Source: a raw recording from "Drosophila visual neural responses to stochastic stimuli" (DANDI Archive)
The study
The authors alter ion channel expression in single cell types of the fly's motion-detection circuit and ask how the timing of excitatory and inhibitory inputs relates to the speed tuning of the direction-selective T4 and T5 cells. Tm3 is one of the excitatory inputs to T4.

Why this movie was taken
It is one of many recordings made to measure the visual responses of circuit neurons in control and manipulated flies. This one, going by its label (Tm3_GC6f_Mi1), is a genetic control: Mi1 driver, no manipulation; female. Tm3 neurons in the optic lobe of a living fly express GCaMP6f (brighter when calcium rises), imaged by two-photon microscopy (930 nm). One grayscale panel; scale not recorded. The clip runs 0 to 59.69 s, 195 frames, about 0.31 s apart, each averaging 4 raw frames, so faster changes are blurred. Times assume 13 Hz (the series header says 3 Hz, taken to be an error). It is an excerpt from late in the session (raw frames 10137-10916 of 11577). Visual stimuli were used, but what was shown during this clip is not stored. Stripes or uniform flicker are probably stray stimulus light. Frames appear already motion-corrected (possible black margins or jumps); 1 px smoothing, fixed contrast, no bleaching correction. The clip was not chosen for content and may be uneventful.

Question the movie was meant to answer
Does Tm3 calcium fluorescence change over time in this control fly during a visual-stimulus session, and if so, where and when?

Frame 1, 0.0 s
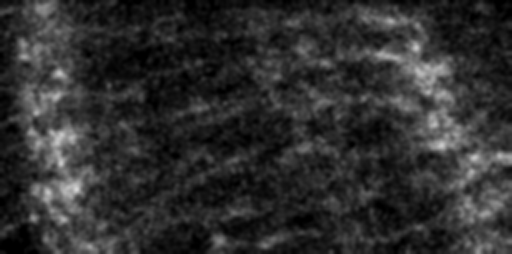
Tm3 neurons are columnar cells of the fly's optic lobe, repeated across the retinotopic map. Known anatomy places their cell bodies outside the medulla, their arbors in several medulla layers, and their axon endings in the lobula. Their main input, the lamina neuron L1, releases glutamate and hyperpolarises to light, so a light increase relieves inhibition and Tm3 depolarises. The switch is not one synapse: Tm3 loses its light responses in animals lacking the glutamate-gated channel GluClα throughout, but keeps them when only its own GluClα is removed, and GABA receptors also contribute (PMC6845231). Calcium enters, and Tm3 excites T4 dendrites in layer M10 with acetylcholine. T4 compares this input with others, including Mi1 and delayed or inhibitory partners, to detect the direction of moving bright edges, so Tm3's timing matters for T4's speed tuning. This control carries the Mi1 driver without a channel manipulation, giving the baseline for flies in which Mi1 is altered.

GCaMP6f is brightest in two patchy bands, where Tm3 membrane is densely branched; these are probably arbor layers of the medulla, though I cannot assign layer numbers. Thin, roughly parallel neurites cross the dim zone between them, as expected of Tm3 fibres linking layers column by column. In the close-up, the band breaks into clumps, perhaps arbors of neighbouring columns. Brightness here mixes indicator amount, membrane density and calcium, so a single frame cannot show which cells are active.

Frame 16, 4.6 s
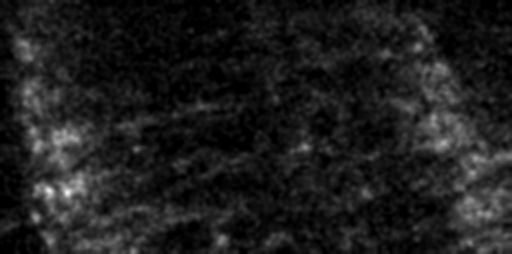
Tm3 calcium probably rose briefly and then fell, and the two ends of the arbor bands parted company. GCaMP6f in the large clumps of one band dipped at 0.9-1.2 s, jumped by 1.5 s and declined to 3.1 s, then partly recovered at 3.7-4.3 s and was low again at 4.6 s. The opposite band's uppermost arbors peaked slightly earlier, at 1.2 s. The clumps keep their places while changing brightness, which fits calcium changing within the same arbors. A light increase relieving inhibition of Tm3 could cause the rise, and restored inhibition plus calcium extrusion the fall, but the stimulus is unknown.

The upper arbors of both bands, and the fibre entering one of them, were bright until about 2 s, lost most of that signal by 3.1 s and did not recover when the clumps did. Columns viewing different parts of space may therefore have differed in drive: sustained drive ended for the upper ones while the lower ones were still driven in short bouts. Some neurites also sharpen or disappear, so a small focus shift could contribute. One such cycle cannot establish a visual response.

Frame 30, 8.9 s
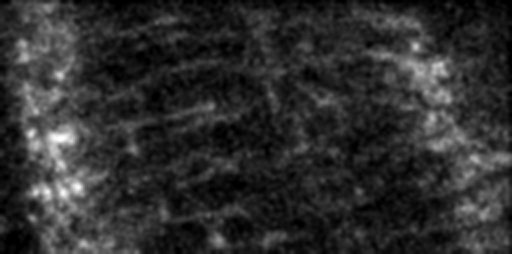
Tm3 calcium probably rose again, this time starting in the columns that had faded most. Apart from small flickers in the clumps, both bands stayed low through 6.2 s. By 6.8 s GCaMP6f recovered at the previously faded upper end of both arbor bands and in a neurite entering one of them. Matched recovery at the same end of both layers fits the same Tm3 columns depolarising. The large clumps farther along the first band did the opposite at first, sinking to their lowest level at 7.7 s while the upper arbors were already raised, and then brightened by 8.3 s and more by 8.9 s. The opposite band's far end rose only slightly.

This opposed timing could reflect different parts of the retinotopic map receiving light changes at different moments, each column's Tm3 being released from inhibition in turn. It argues against stray light or a change of laser power, which would move both ends together. Thin neurites come into view by 8.9 s; rising calcium would reveal them, but tissue moving through the focal plane could too. A second rise makes fluctuating drive more plausible, but without the stimulus record it cannot be called a visual response.

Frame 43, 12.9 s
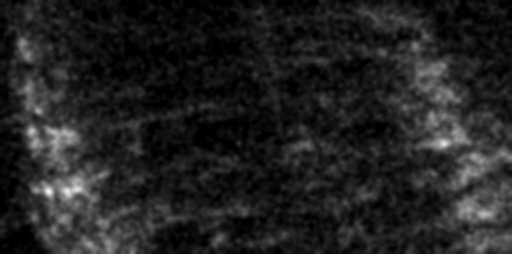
Tm3 arbors in one band probably had two quick calcium rises in succession. After 8.9 s their large clumps dimmed to a low at 9.8 s, jumped at 10.5 s above their 8.9 s level, and were low again by 11.1 s. By 11.7 s they jumped once more, held to 12.0 s, then fell through 12.3 s to 12.9 s. GCaMP6f following short depolarisations would give this shape, as influx is quicker than calcium clearance and dye unbinding. One connecting neurite brightens with the clumps at 11.7 s, and the clumps and that neurite remain recognisable while dimming, which favours calcium over a change of focus, although some blurring at the low points suggests small movement.

The opposite band behaved differently. Its upper arbors and the fibre entering them stayed raised from before 8.9 s until about 12 s, then sank by 12.9 s to the level seen before their rise, while its lower clumps held. Sustained drive to those columns therefore probably lasted about five seconds, on top of which the first band's clumps were driven in shorter bouts. Its arbors may belong to other columns, or respond more weakly to the same brief inputs.

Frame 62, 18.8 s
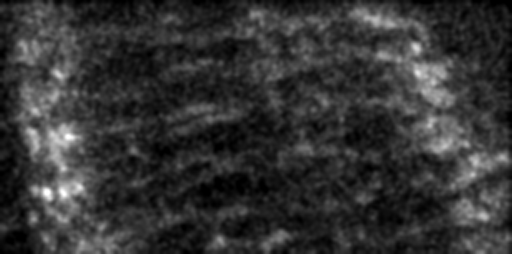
Tm3 calcium probably rose briefly, fell, and then rose more widely, beginning in the upper columns. The clumps of one arbor band and a neurite leading toward them brightened together at 13.5-13.8 s, dimmed by 14.5 s, flickered up slightly near 15.3 s and reached a low at 16.6 s. From 16.9-17.2 s GCaMP6f then rose at the upper end of both bands and in the fibre entering the opposite one, nearly doubling in that fibre. The clumps climbed with and after this, recovering by 17.8 s, and by 18.8 s many connecting fibres were brighter too. This restores some support for drive shared across layers, as expected if many Tm3 cells are released from inhibition together.

The wider rise comes about ten seconds after the one at 6.8 s and again starts in the upper columns, which hints at a repeating input. The gain is largest toward the upper end of both bands. Fibres becoming visible fits more calcium in them, though paired neurites appear where a single one lay at 13.8 s, so a small focal shift may contribute. The dark margin beside the first band stays dark, which argues against uniform stray light as the main cause.

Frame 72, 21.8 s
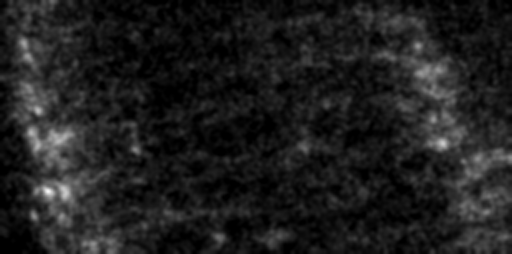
Tm3 arbors in the first band probably went through another calcium cycle while sustained drive held the upper columns up, and then that drive ended. The large clumps dimmed by 19.4 s, stayed mostly low to 20.3 s, jumped at 20.6 s with a neurite leading into them, and faded by 21.8 s. The opposite band's upper arbors and their fibre stayed raised throughout and joined the 20.6 s jump, so the brief input reached both bands, while the lower arbors changed little. The difference may lie in which columns each band samples, or in how a cell handles calcium along its length.

The final drop is different. Between 21.5 and 21.8 s connecting fibres nearly vanish, including the one entering the opposite band, and the upper ends of both bands fade within one frame, while the lower clumps' beads persist. The tissue did not shift sideways at that step. Ending sustained drive to the upper Tm3 columns explains this well, and it follows the similar losses near 2.5 and 12.5 s at about ten-second spacing. A tilt in depth could still contribute.

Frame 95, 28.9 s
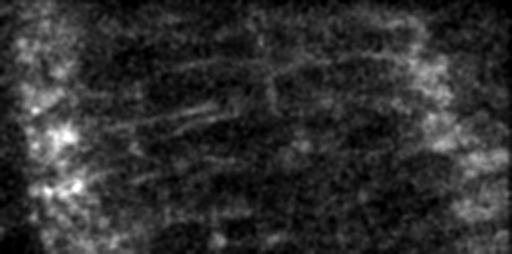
Tm3 arbors in the first band probably had a strong local calcium rise, building from 22.2 s to a peak at 23.7 s and gone by 24.3 s. At the peak GCaMP6f had risen most in the large clumps and the neurites running into them, while the beads at the band's outer edge changed less and the opposite band's upper arbors stayed low. Clump and neurite brightening together fits depolarisation spreading through the same Tm3 processes. The clumps then sank to a low at 26.5 s. The beads stayed visible even then, so they may be varicosities holding more indicator or higher resting calcium.

A wider rise followed, and again began at the upper end: the opposite band's upper arbors and the upper part of the first band brightened from 27.4-27.7 s, the large clumps jumped at 28.0 s, dipped at 28.6 s and were higher at 28.9 s, when fine neurites, including a close pair, stood out across the tissue. This is the third such onset, each about ten seconds after the last, so release of many upper Tm3 columns by a repeating input now seems likely. Small movement may sharpen some neurites.

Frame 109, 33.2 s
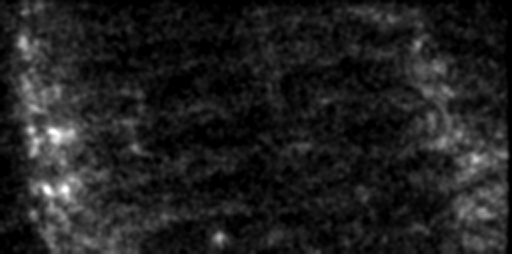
Tm3 arbors in the first band probably had repeated local calcium rises, ending with a strong one held for about a second. The large clumps dimmed to a low at 30.2 s, rose by 30.8 s, dipped to 31.1 s, and jumped at 31.7 s. GCaMP6f peaked near 32.3 s and was still high at 32.6 s, with neurites now visible running into the lower clumps.

The opposite band's upper arbors and the fibre entering them rose with the clumps at 30.8 and 31.7 s, then stepped down at 32.0 s and kept fading to 33.2 s while the first band stayed high for several more frames. Tissue drifting out of focus as a whole would not dim one band while the other held its peak. Separately driven columns, or calcium handled differently along one cell, fit better, although a tilt of the focal plane could also separate the bands. The step ends about five seconds of raised signal in the upper columns, like the drops near 12.5 and 21.8 s.

By 33.2 s the clumps had dimmed, and the lower group had lost its portion nearest the incoming neurites as those neurites faded. Ending drive and calcium clearance could explain both.

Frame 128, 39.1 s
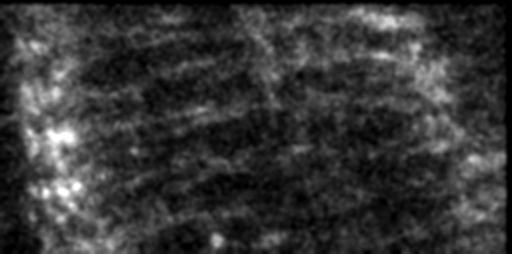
Tm3 calcium probably rose briefly twice in the first band and then rose across much more of the tissue. The large clumps brightened at 34.2 s and dimmed by 34.8 s. Connecting neurites dimmed with them at 34.8 s and were back by 35.1 s, so focus cannot be excluded for that fall. A second brief rise came at 36.6 s: the clumps, a close pair of neurites and the lower neurites brightened together for a single frame while the opposite band's upper arbors stayed at their low level. A short depolarisation of the first band's cells fits that local change.

GCaMP6f then rose in the upper columns, first in the opposite band's upper arbors and the fibre entering them from 37.5 s, very strongly in the uppermost arbors at 38.8 s, and in the clumps and many fibres by 39.1 s. Many Tm3 cells released from inhibition together would do this; the opposite band's lower arbors gained much less. Onsets near 17, 27.5 and 37.5 s are about ten seconds apart, as a repeated stimulus would give. The tissue also shifts slightly, so movement may add to the gain.

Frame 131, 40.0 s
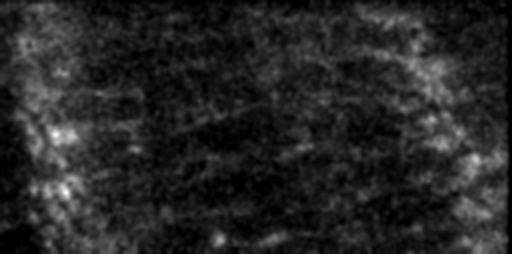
Tm3 calcium in the first band probably stayed high for about half a second, then began to fall as drive ended. GCaMP6f peaked near 39.4 s in the upper clump, remained strong there and in the lower group at 39.7 s, and dropped clearly by 40.0 s. Both clumps keep their places while dimming, which fits calcium being pumped out and leaving the indicator within the same arbors.

The opposite band did not follow as a whole: its uppermost arbors faded, but its middle and lower arbors held or brightened slightly. Those columns may still have been driven, or have cleared calcium more slowly.

However, the close pair of neurites, sharp through 39.7 s, is largely gone at 40.0 s, other fibres fade with it, and the frame shifts at that same step. A sudden focal change therefore probably makes the fall look steeper than calcium clearance alone.

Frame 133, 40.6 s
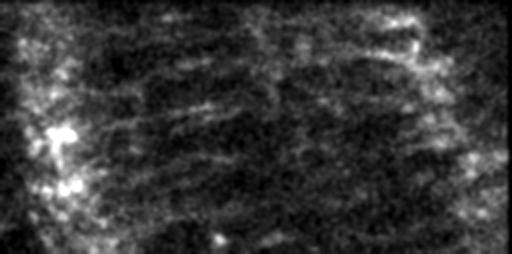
Tm3 calcium in the first band probably rose again within 0.6 s. GCaMP6f brightened stepwise in both large clumps at 40.3 and 40.6 s, and a process running from the upper clump toward the lower group lit up with them. Depolarisation of connected Tm3 branches, opening calcium channels along them, would give this joint rise. The opposite band's uppermost arbors and the fibre entering them nearly doubled too, while its lower arbors gained much less, so any renewed drive was uneven across columns or layers.

The close pair of neurites also returned, and even the bright bead at the lower edge of the dim zone gained. Unequal gains argue against uniform stray light. The clumps ended brighter than before the dip although the tissue did not return to its earlier sideways position, so the rebound is not simply the same view coming back. A brief lapse in drive followed by a new input can explain the dip and rebound; a short excursion in depth remains possible, in which case calcium may have stayed high underneath.

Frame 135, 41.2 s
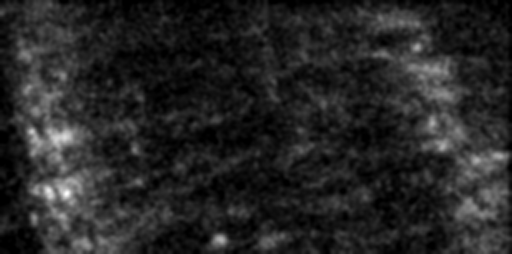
Tm3 calcium probably began to fall within 0.3 s, fastest in the upper columns. By 40.9 s GCaMP6f had dropped by more than a third in the fibre entering the opposite band and markedly in that band's upper arbors, but only moderately in the first band's large clumps, while the outer beads stayed bright and many connecting fibres remained visible. The process running between the clumps dimmed much more than they did. That fits drive ending and calcium being pumped out. A thin process has more membrane for its volume, so it may clear calcium faster than the clumps, though it could also have slipped out of the focal plane.

By 41.2 s the clumps had dimmed sharply, the upper fibre had fallen to half its peak, and many fibres, including the close pair, were faint. The opposite band's middle and lower arbors largely held, as did the bead deep in the dim zone, so this was not a uniform loss of light. Calcium clearance after a brief input could produce both steps, but a loss spread across fibres is also what tissue movement would give, so the second step is weaker evidence for calcium.

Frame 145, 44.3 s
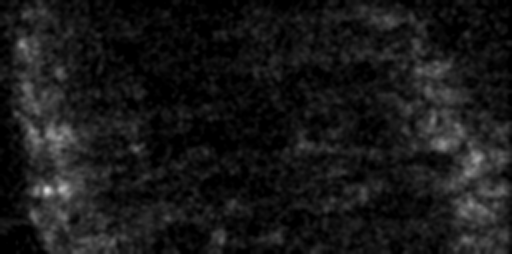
Tm3 calcium probably rose again by 41.8 s and then declined, first in the upper columns and then in the clumps. GCaMP6f climbed in the opposite band's upper arbors from 41.5 s and in the first band's clumps at 41.8 s, with fibres across the dim zone brightening at the same time.

The decline was staggered. The fibre entering the opposite band and that band's upper arbors fell steeply at 42.2-42.5 s, ending about five seconds of raised signal there. The clumps were still bright at 42.2 s and dimmed more slowly through 42.8 and 43.4 s while some fibres remained traceable, as expected when drive ends and calcium is pumped out and leaves the indicator. The lower group's beads outlasted its portion nearest the incoming neurites, fitting more indicator or higher resting calcium there.

By 44.3 s the whole tissue was near its dimmest: most fibres had faded, the clumps were weak, and the opposite band's lower arbors had lost only a little. Low calcium in most Tm3 cells would do this, with those arbors less dependent on the drive that had stopped; some tissue movement may have deepened the last step.

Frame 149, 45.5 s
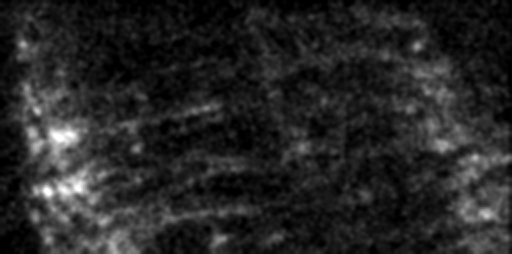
Tm3 calcium in the first band probably rose again within about 0.6 s and stayed raised through 45.5 s, while the upper columns stayed quiet. Thin neurites running into the lower group were already back at 44.6 s, when the clumps had gained modestly, and GCaMP6f then jumped in both clumps and those neurites by 44.9 s. Signal growing together in neurites and the arbors they enter fits calcium influx along connected processes, though some refocusing after the dim moment at 44.3 s could help the first step. In the lower group, the portion nearest the incoming neurites gained most while the neighbouring bead dimmed slightly, which fits a local rise better than stray light.

A slight dip at 45.2 s with the neurites still in view, then the highest level at 45.5 s, may be fluctuating drive or small movement.

The opposite band did not follow as a whole: one lower patch brightened sharply at 44.9 s, but its upper arbors and the fibre entering them stayed near their low level. Its columns may have received different drive, or its processes may handle calcium differently.

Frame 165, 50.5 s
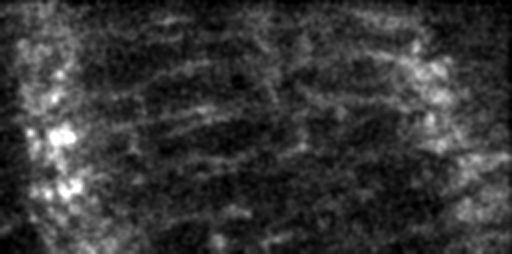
Tm3 calcium in the first band probably stayed high until about 46.5 s, fell within 0.6 s, then climbed over two to three seconds to a wider peak. At 46.5 s both large clumps were still bright although the opposite band's upper arbors were low, so drive there was probably local. By 47.1 s GCaMP6f had dropped sharply in the clumps while the bead deep in the dim zone held, which rules out a uniform loss of light.

Recovery was staggered: the opposite band's upper arbors and the fibre entering them brightened from 47.4 s and had doubled by 47.7 s, but the clumps rose mainly from 49.5 to 50.5 s. Upper columns were therefore released from inhibition first, the same order as at 17, 27.5 and 37.5 s.

This onset follows those by about ten seconds again, and the raised phases each last about five seconds. Such regular switching, with other changes running faster in the clumps, is what alternating stimulus and rest would produce. Movement locked to the same schedule could add to it, but a slow drift would not switch so regularly.

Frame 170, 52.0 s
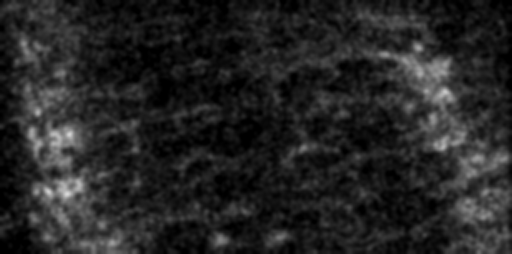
Tm3 calcium in the first band probably peaked at 50.8 s and then fell as drive ended, mostly in one quick step. GCaMP6f was at its highest there in both large clumps and the beads above them, with the close pair of neurites clearly visible, then dropped steeply by 51.1 s. The clumps lost little more through 51.7 s and were weaker and more broken up by 52.0 s. A fast loss with a slow tail could reflect calcium being pumped out toward rest, but the neurites blurred and dimmed at the same step, so a small focal shift may have steepened it.

The opposite band shared that step less: its upper arbors fell about half as much as the clumps, held from 51.1 to 51.7 s and dimmed by 52.0 s, with the fibre entering them still distinct. The bead deep in the dim zone also persisted, so stray light switching off is unlikely. Tm3 processes there were probably still under the sustained drive that had raised them since 47.5 s, while the clumps lost a briefer input; a tilted focal plane remains possible.

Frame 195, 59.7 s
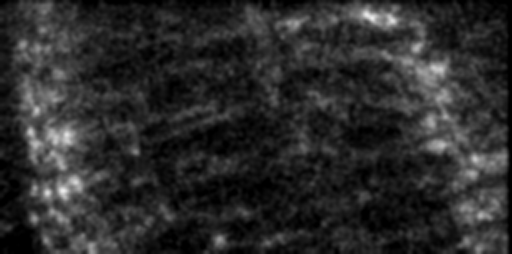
Tm3 calcium in the upper columns fell at 52.3-52.6 s, ending another raised phase of about five seconds, while the first band went on rising in brief bouts. GCaMP6f jumped in its clumps at 52.9 s and again at 54.5 s with the neurites leading toward them. The fibre entering the opposite band stayed low at 52.9 s, and at 54.5 s that band changed little apart from a brighter lower patch, so drive was probably local. By 56.0 s the clumps had dimmed but kept their outlines, as expected of calcium clearance, and they sank to a low at 57.8-58.2 s.

The closing rise began elsewhere: the opposite band's upper arbors and fibres brightened from 58.2 s, and the clumps jumped strongly at 59.4 s and fell back by 59.7 s. Release of many Tm3 cells from inhibition could do this. It is the sixth such onset, again about ten seconds after the last, and a steady schedule of this kind points to the visual stimulus more than to spontaneous drift. The tissue also shifts slightly with the cycle, so movement may contribute, and without the stimulus record the link remains an inference.

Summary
Tm3 neurons relay light increases to T4. In known circuitry, brightening silences glutamate release from L1; through GluClα and GABA receptors at several synapses, this frees Tm3 to depolarise, admit calcium and excite T4 (PMC6845231). GCaMP6f marks two arbor bands, probably medulla layers, joined by column-by-column neurites.

Tm3 calcium probably changed on two time scales. The upper arbors of both bands and the fibres crossing between them switched between a raised and a low state, about five seconds each, repeating every ten seconds: raised until about 2.5 s, then at about 7-12.3, 17-21.5, 27.5-32, 37.5-42, 47.5-52 s and from 58.2 s. Above the display floor, signal in the raised state was about 2-fold in the upper fibre, 1.5- to 1.9-fold in the upper arbors and only 1.1- to 1.2-fold in the large clumps and the opposite band's lower arbors. The large clumps instead rose and fell within a second or two throughout, in both states, with strong peaks at 1.5, 10.5, 11.7, 20.6, 23.7, 32.3, 40.6, 45.8, 50.8, 54.5 and 59.4 s among others.

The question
Yes: GCaMP6f fluorescence changes over time, and where and when can be stated. The regular switch is strongest in the upper columns, and faster fluctuation in the first band's clumps. Calcium is the likely main cause. Averaged over the two states, largely the same structures appear at different brightness, and dim tissue at the lower end hardly changes, which argues against stray light. A cycle of 10.1-10.3 s is also the strongest rhythm in four other flies of this dataset, two of them controls, so it probably follows the visual stimulus schedule. This remains an inference without the stimulus record, and the seconds assume 13 Hz. Tissue position shifts slightly with the same cycle, so movement locked to the stimulus cannot be excluded, and how much of each single step is calcium is unresolved. One control recording says nothing about manipulated flies.

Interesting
1. The raised state lasts about five seconds, yet Tm3's calcium response to an unchanging bright flash is transient (PMC6845231). Ongoing contrast changes within each stimulus period would keep upper Tm3 columns raised. High confidence in the rhythm, moderate in its cause. Test: align the full trace to stimulus times and co-image a calcium-insensitive red marker.

2. The clumps often peak just after the upper columns have switched off, as at 23.7, 32.3 and 45.8 s. Their columns may see another part of space, or be freed when the stimulus gives way to its background. Low to moderate confidence, as a tilted focal plane could separate the regions. Test: map receptive fields of each region with local flashes, imaging both layers volumetrically.

3. Some beads stay bright when neighbouring arbors dim, as at 44.3 s. They may be varicosities with more indicator or higher resting calcium. Low to moderate confidence. Test: express a presynaptic marker and a ratiometric or lifetime calcium sensor.

